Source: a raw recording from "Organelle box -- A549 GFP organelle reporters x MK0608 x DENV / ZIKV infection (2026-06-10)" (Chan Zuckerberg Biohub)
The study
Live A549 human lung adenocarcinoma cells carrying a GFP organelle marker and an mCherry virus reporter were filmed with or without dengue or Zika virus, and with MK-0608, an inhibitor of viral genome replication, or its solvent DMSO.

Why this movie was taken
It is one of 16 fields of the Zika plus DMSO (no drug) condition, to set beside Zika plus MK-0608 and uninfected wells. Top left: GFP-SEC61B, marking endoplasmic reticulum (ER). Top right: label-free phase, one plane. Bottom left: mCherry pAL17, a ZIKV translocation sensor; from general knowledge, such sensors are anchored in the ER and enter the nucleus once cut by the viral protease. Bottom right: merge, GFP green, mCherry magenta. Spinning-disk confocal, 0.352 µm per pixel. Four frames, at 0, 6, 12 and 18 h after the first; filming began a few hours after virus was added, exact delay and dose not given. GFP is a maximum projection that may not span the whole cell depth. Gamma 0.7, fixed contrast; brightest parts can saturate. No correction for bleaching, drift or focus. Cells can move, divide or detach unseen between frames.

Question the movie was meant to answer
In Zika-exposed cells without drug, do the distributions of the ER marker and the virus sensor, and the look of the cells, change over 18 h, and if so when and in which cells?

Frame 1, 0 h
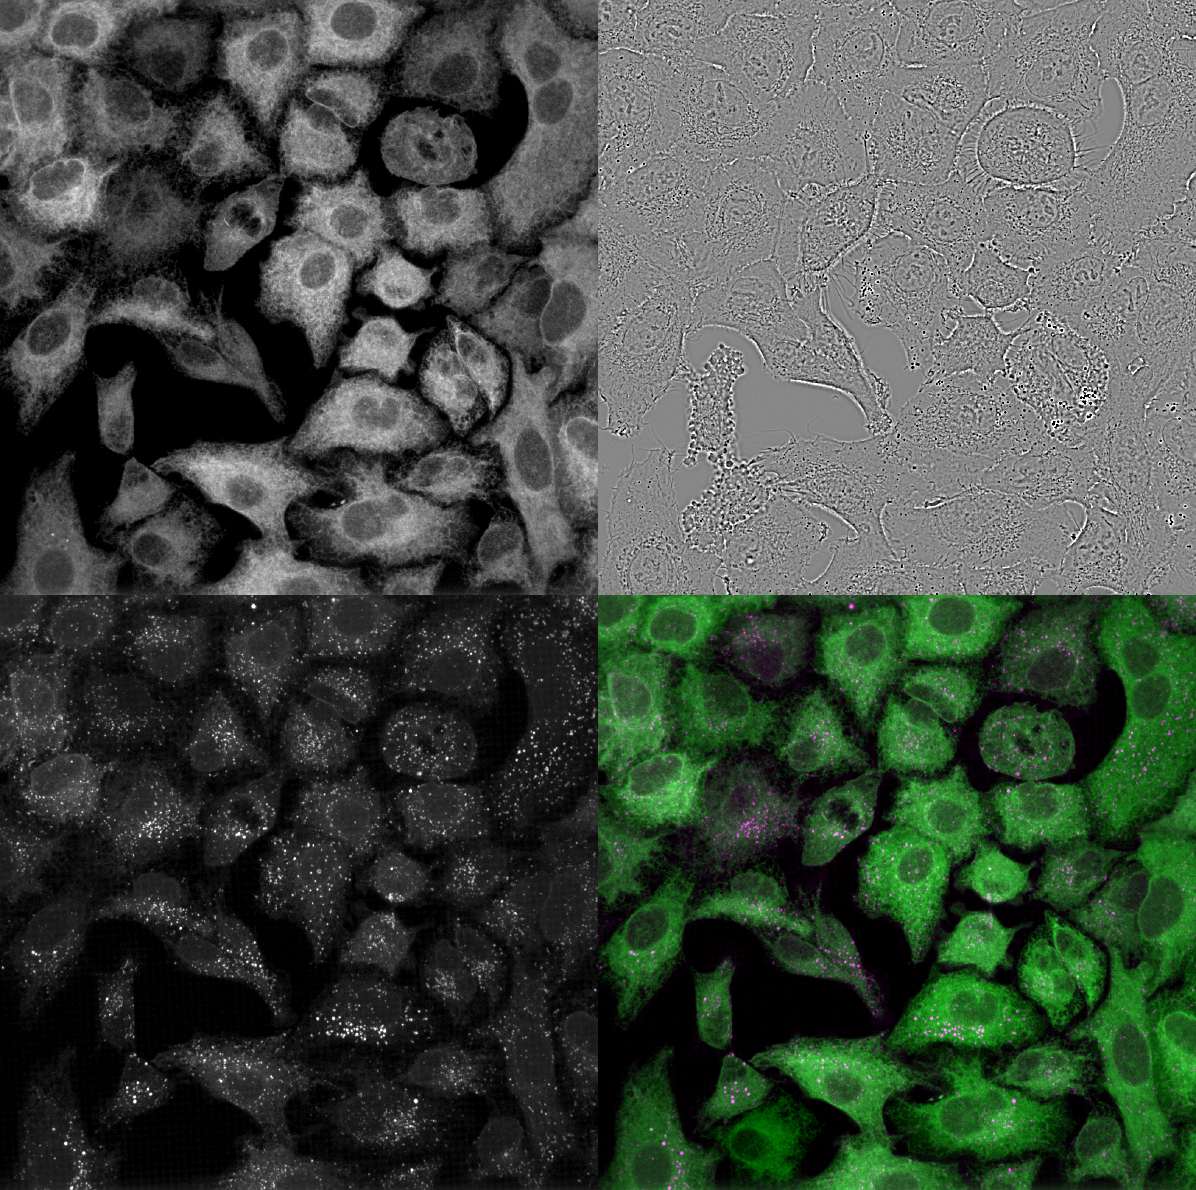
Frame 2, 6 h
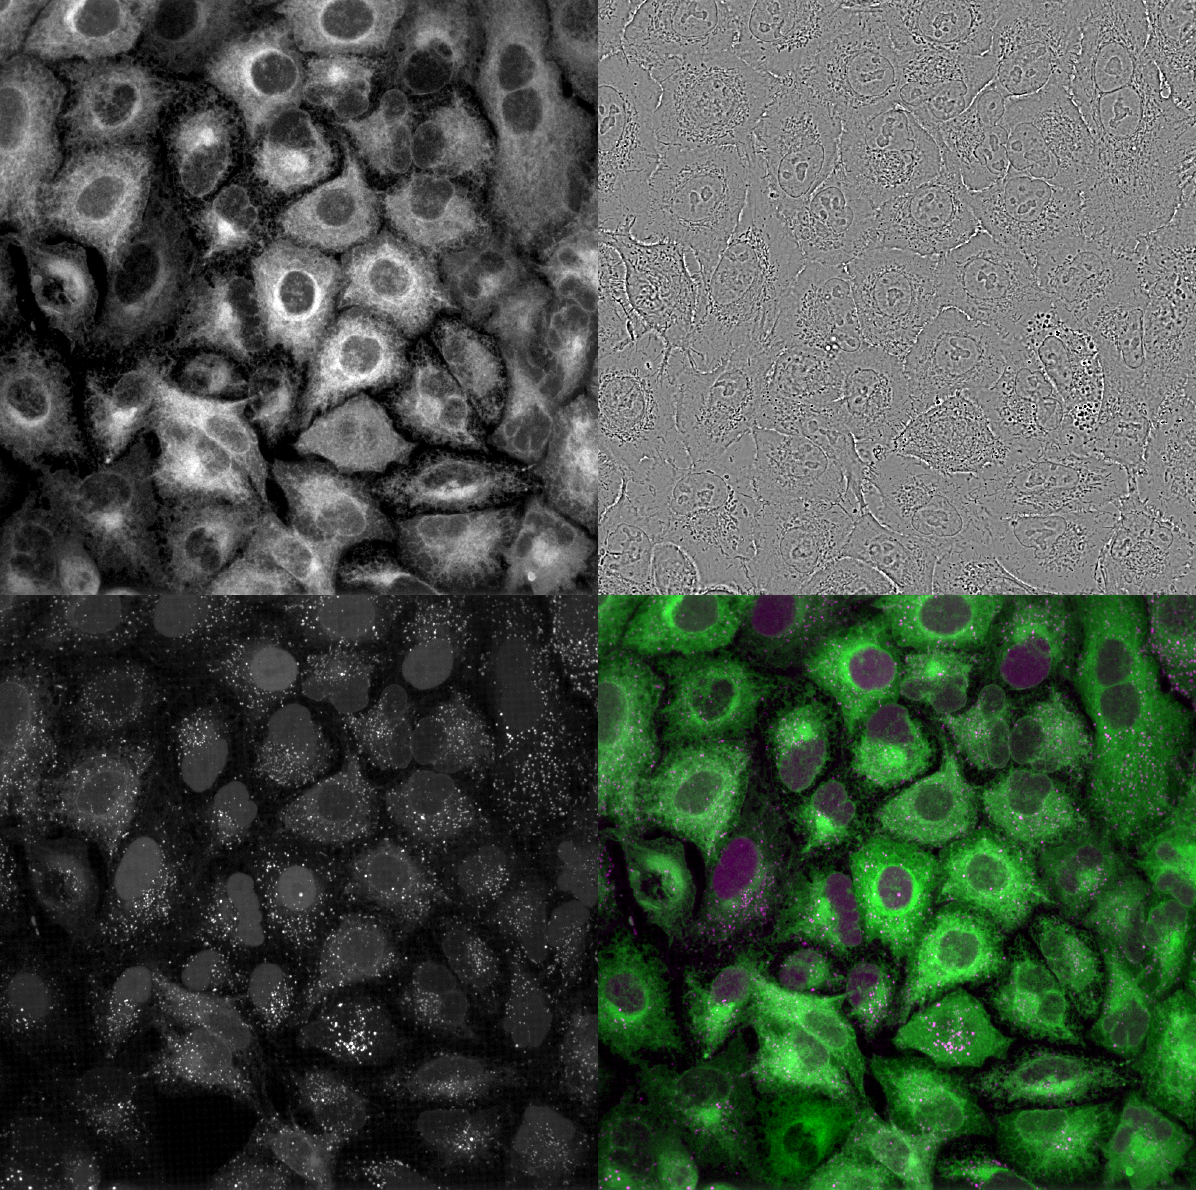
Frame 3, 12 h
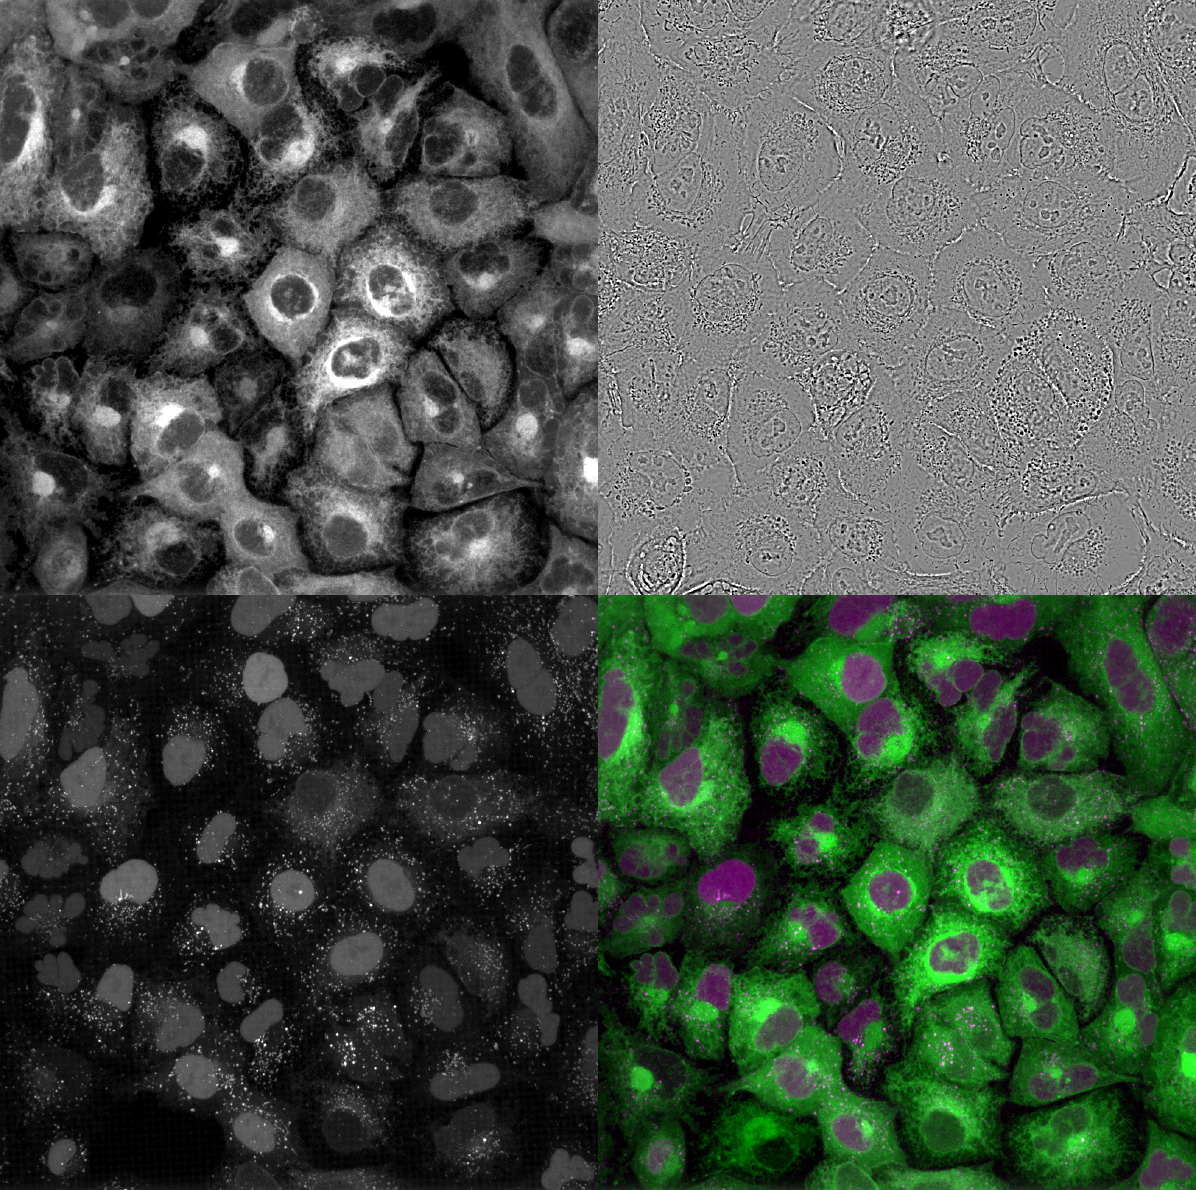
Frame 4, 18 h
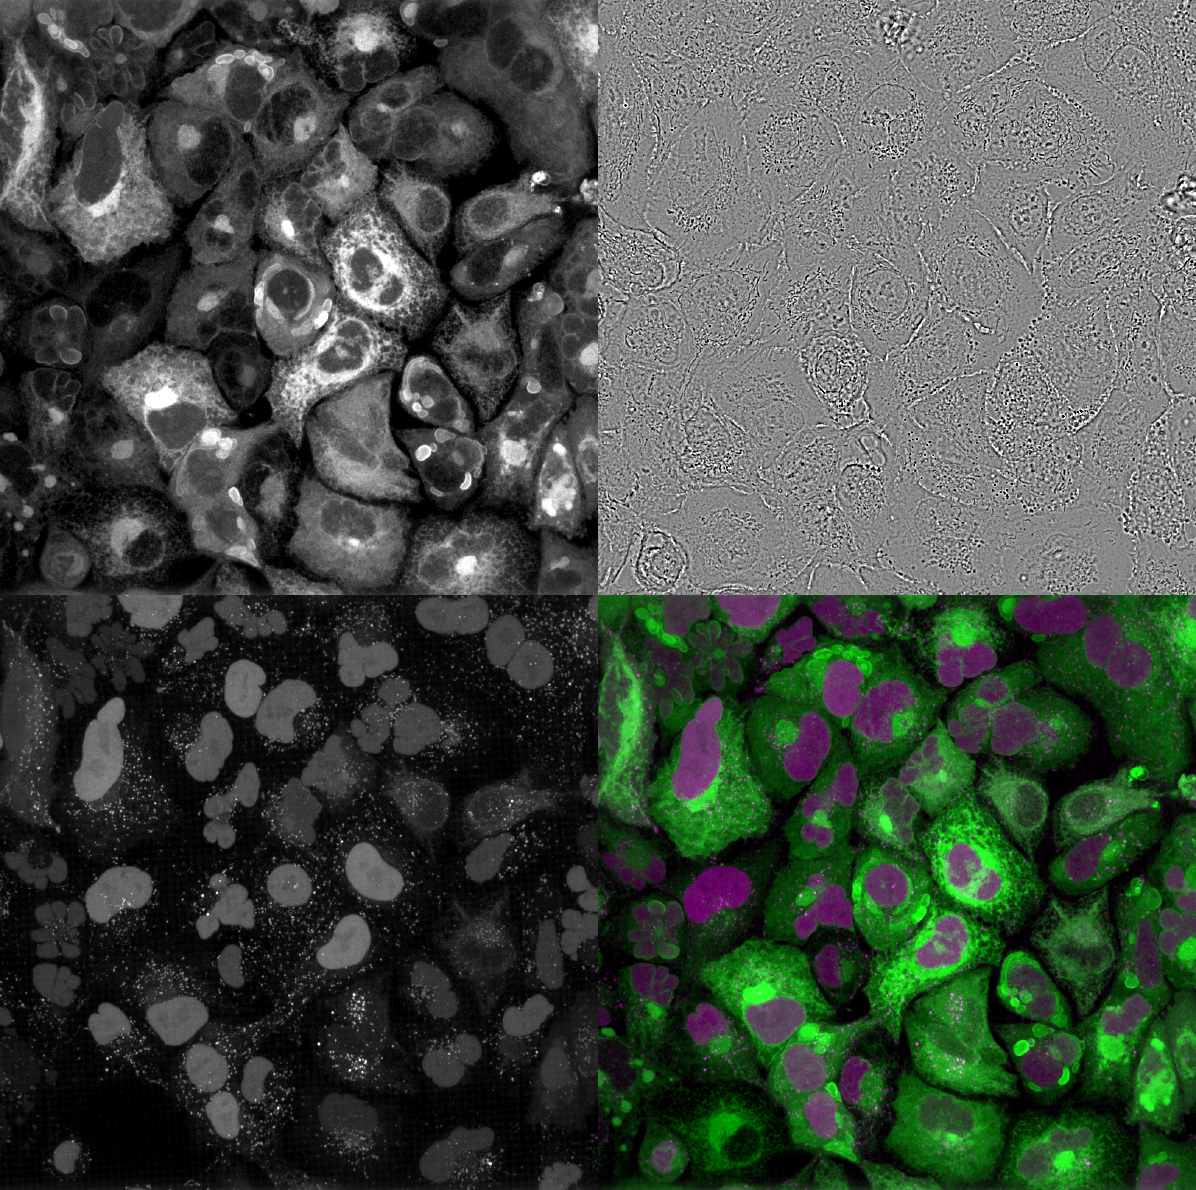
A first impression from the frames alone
A smooth, non-lacy ER texture at 12 h appears to forecast sharply edged ER bodies at 18 h. Seen: at 12 h these cells have an even, almost structureless SEC61B signal, unlike the lacy ER of most infected neighbours. At 18 h the cells in the same places carry curved slabs or sharp bright bodies near the nucleus or cell edge, over a still smooth background. The two neighbouring ring cells that kept a granular, reticular ER at 12 h become honeycombed instead. Inference: loss of the tubular network may be a distinct step, after which membrane condenses into stacked sheets, whorls or crystalloid ER. The smooth signal could be densely packed ER below resolution, or SEC61B/GFP that has partly left the normal network. The notes list the two late forms but not this possible 12 h predictor. Identity across the 6 h gaps is probable, not proven.

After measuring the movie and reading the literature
Smooth-looking ER often precedes bright ER bodies
In four fields from one Zika-infected well, 17 of 31 cells whose endoplasmic reticulum looked smooth at 12 hours held bright, sharply edged bodies by 18 hours, against 11 of 44 intermediate cells and none of 51 that still looked lacy.

What is missing comes first: no independent scorer, second infected no-drug well, frames inside the 6 h gaps, EM or FRAP. The result below is an association, not a mechanism.

Zika-infected A549 cells here end in different ER states. Some keep a lacy network, which in the two ring neighbours opens into honeycomb; others hold curved slabs and rimmed bodies bright in SEC61B. The first reader proposed that loss of lace at 12 h forecasts the bodies. By eye the named cells behave so, and two more show lacy, smooth, then bodies. But shuffled scoring called one of the named pair only intermediate, and automated texture does not separate the other from the granular ring cells.

Beyond chosen cells, I linked infected nuclei from 12 to 18 h in four fields of one well, scored bodies at 18 h, and scored shuffled 12 h crops without outcome labels. Bodies followed in 0 of 51 lacy, 11 of 44 intermediate and 17 of 31 smooth cells (odds ratio 9.3 for smooth versus rest; within-field permutation p 0.0002). The contrast survives dropping the index cells, distant links, and cells that may already have bodies. Automated texture agrees only weakly (AUC 0.66, brightness-adjusted 0.62). I had seen the fields before scoring, and 27 ambiguous cells were left out.

So lace at 12 h argues against bodies at 18 h; smoothness raises their frequency but is neither sufficient nor fully required. At 18 h the crude detector finds fewer objects in one MK-0608 and one uninfected field, though it also finds objects there at 0 h, and one uninfected cell has similar bodies.

Could the imaging make it? In part. A reduced maximum projection with gamma can blur lace in a thick cell, and there is no z-stack. Lacy and smooth neighbours in one frame argue against field-wide focus loss. Freely diffusing GFP is unlikely in the ring cell, whose nucleus is dark (0.33), and smooth cells have lower ratios than lacy ones. Yet the ratio does not mark the fate: intermediate body cells match lacy cells (0.74, 0.71), and smooth cells match with or without bodies (0.43, 0.49). ER broken up or packed below resolution is my inference. Bodies may be whorls, stacked sheets or dilated ER.

The record reports none of this. Nearest is PMC8026990: drug-induced whorls from Sec61beta-positive precursors, without virus. What is left as new is the same-cell link in Zika infection; the search covered openly licensed papers only. Decide by blind scoring in other wells, 5 to 10 min filming, z-stacks, FRAP and correlative EM.

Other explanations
Rivals overlap.
1. Shared late stage, smoothing not a step towards bodies: about 40%. For: six-hour gaps; five cells may already have bodies at 12 h. Against: nuclear mCherry (AUC 0.55) separates outcomes poorly. Nuclear area (0.62, p 0.06) is nearly as good as automated texture, but the eye-scored contrast holds in both halves of each.
2. Thickness, projection or focus: about 20%. For: GFP is a maximum projection, reduced in size with gamma 0.7, which can blur lace in a thick cell; a cell with untranslocated sensor (360,450) and an infected cell (540,100) look smooth without bodies. Against: lacy and smooth neighbours share each image; field sharpness does not fall. No z-stack to settle it.
3. SEC61B/GFP released from ER: about 10%. For: flat signal to the cell edge; ratio 0.64 and 0.72 in two smooth body cells. Against: smooth cells have lower ratios than lacy ones, p 0.002. A large complex kept out of the nucleus is not excluded.
4. Bodies are dilated ER vacuoles: about 35%. For: bright rims; Zika ER vacuoles are known. Against: many are filled.
5. Wrong identity across frames: about 5% as main cause; short links give the same result.
6. Scorer bias: about 15% as main cause; the automated metric is much weaker.

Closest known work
Nearest opened: PMC8026990 (passages): strong ER stress condenses GFP-Sec61beta, then ER whorls emerge from tubular-vesicular precursors, seen live. Same: marker and a two-stage order. Differs: thapsigargin in NRK cells, no virus; local condensed precursor, not a cell-wide smooth look.
PMC10754076 (passages): live SIM of Zika-infected cells; ER clusters merge into perinuclear replication compartments. Differs: not smooth periphery or late bodies.
PMC7708840 (passages): Zika makes dense tubular matrices in central ER, Sec61beta-GFP. Differs: fixed at 48 h, no fate.
PMC9640912 (passages): live dengue reporter, perinuclear ER signal rises with infection. Differs: my term search for smooth, whorl and vacuole found no match.
PMC6971992 (passages): review of Zika ER vacuoles and paraptosis-like death; cites Monel 2017, not opened. Differs: no preceding smooth state in passages read.
PMC12699421 (opened, 2,336 characters available): none of the search terms found.
Left as new: only the same-cell association of a smooth look at 12 h with bodies at 18 h in Zika-infected cells.

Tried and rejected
Automated texture as sole evidence: tied to brightness, contaminated by neighbouring cells, and does not separate the named cells cleanly (a check stopped on a printing error and was rerun). Crude body detector: misses elongated bodies and catches perinuclear masses and debris; main movie 13, 10, 12, 31 over the four frames, MK-0608 field 15, 6, 4, 5. mCherry segmentation also outlines ER patches in cells with untranslocated sensor; excluded by eye. Nucleus/cytoplasm ratio as a fate marker: rejected. Field-wide focus loss, drift and saturation: sharpness does not fall, saturated pixels 0.4% or less, drift up to about 15 px in one field.

